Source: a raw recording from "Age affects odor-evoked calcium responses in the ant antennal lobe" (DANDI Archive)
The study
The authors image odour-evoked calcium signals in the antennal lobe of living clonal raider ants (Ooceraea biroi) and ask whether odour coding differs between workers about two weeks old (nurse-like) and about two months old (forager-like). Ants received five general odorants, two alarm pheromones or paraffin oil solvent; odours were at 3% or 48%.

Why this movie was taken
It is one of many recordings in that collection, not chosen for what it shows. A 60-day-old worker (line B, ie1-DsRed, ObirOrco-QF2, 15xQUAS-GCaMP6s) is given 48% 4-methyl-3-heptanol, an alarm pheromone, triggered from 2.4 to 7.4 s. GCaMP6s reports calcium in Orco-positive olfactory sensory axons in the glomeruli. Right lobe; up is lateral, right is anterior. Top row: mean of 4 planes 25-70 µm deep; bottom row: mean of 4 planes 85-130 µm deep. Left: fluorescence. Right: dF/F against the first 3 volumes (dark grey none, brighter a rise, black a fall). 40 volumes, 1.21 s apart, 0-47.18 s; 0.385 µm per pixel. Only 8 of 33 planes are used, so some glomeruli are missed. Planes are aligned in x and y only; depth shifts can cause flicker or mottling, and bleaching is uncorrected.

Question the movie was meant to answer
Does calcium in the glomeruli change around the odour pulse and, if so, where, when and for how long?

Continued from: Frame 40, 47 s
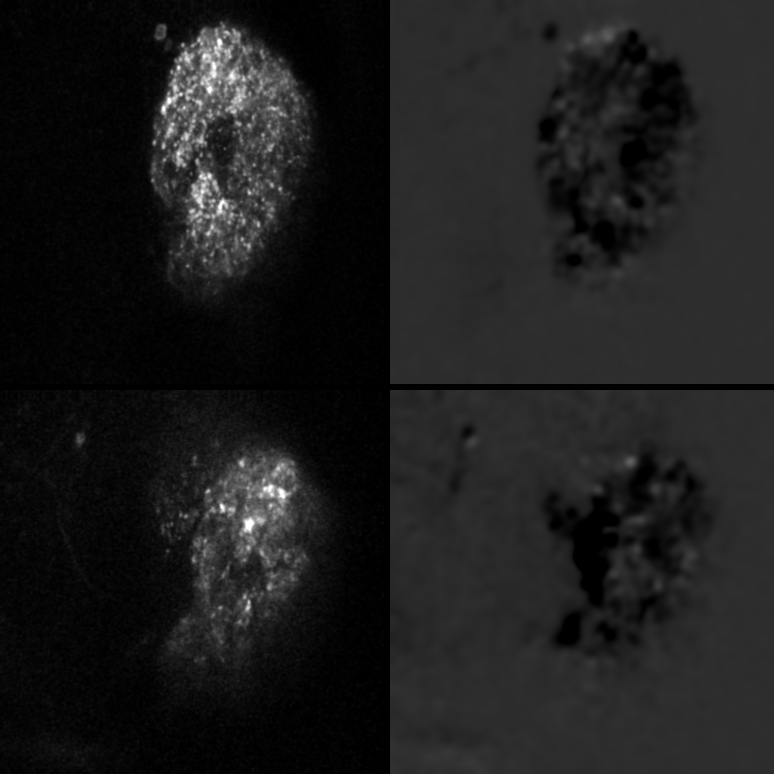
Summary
In the ant antennal lobe, sensory axons sharing an odorant receptor are thought to converge on one glomerulus and pass odour signals to projection and local neurons. GCaMP6s here reports only the Orco-positive axon input. Those axons were dense and finely punctate in shallow planes, coarser and more separate deeper.

After the pheromone pulse (2.4–7.4 s), one spot about 3 µm across on the deep anteromedial margin brightened. It was about 10% above baseline at 10 s, 28% at 11 s and 47% at 17 s, stayed near 30% to 24 s, then fell to about 10% by 27 s and to baseline by the end. Surrounding axons stayed 5–16% low from 7 s on. This is probably a weak odour response.

Most other change was movement. Deep axons dimmed abruptly at 6 s, then shallow axons from about 7 s. At 22–23 s an anterolateral patch and posterolateral puncta brightened together; both weakened at 31 s, faded near 35 and 40–41 s with partial recoveries, and lost most of their gain at 46 s. Different terminals appearing, and distant groups changing in step, fit tissue moving in depth, probably with bleaching. At 47 s the deep lobe had moved only partway back, and its posterior margin stayed dark.

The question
Probably yes, in one small place. The anteromedial spot began to rise at about 8–10 s, peaked at 17 s and had largely faded by 27 s. Its timing differs from the drift, which was greatest at 27–30 s, and in another recording of the same ant with the same odour the strongest deep rise was at the same place. In two other ants, this odour also evoked small local responses that began at about 5–6 s and outlasted the pulse. Doubt remains because the spot also read 15% high at 4 s amid general mottling, neighbouring terminals shifted, its fall came with a change of shape, and no solvent recording was compared. I cannot assign the larger late gains, anterolateral and posterolateral at 27 s, to calcium. Stronger responses could lie in the 25 unsampled planes.

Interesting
1. The anteromedial spot keeps brightening for almost 10 s after the valve closes. Slow odour clearance from the antenna, or persistent receptor or terminal activity, could explain this. In the same ant's other recording the rise lies in a rounded axon cluster about 11 µm across, so the spot may be the edge of one glomerulus. Confidence is moderate that it responds, low in the cause of the delay. Test by measuring odour at the antenna and following that glomerulus through all 33 planes, with solvent trials.

2. The deep posterior axons lose about half their fluorescence and stay dark at 47 s. The same axons lost about half in the other recording with this odour and about a quarter with 3-hexanone, yet each recording began with them bright. That argues against an effect specific to the pheromone or wholly permanent bleaching; recurring drift, recovering bleaching or falling resting calcium remain possible. Confidence is high in the loss, low in its cause. Test with a calcium-insensitive marker in the same axons, then GABA receptor blockers.

3. Anterolateral terminals form a ring around a bright centre from about 22 s, clearest near 27 s, and lose it at 46 s. Sensory axons keep mainly to the glomerulus's outer region in bees (PMC4148592), and may do so here. Confidence is moderate. Test by co-staining synapses and projection neurons through the whole glomerulus.

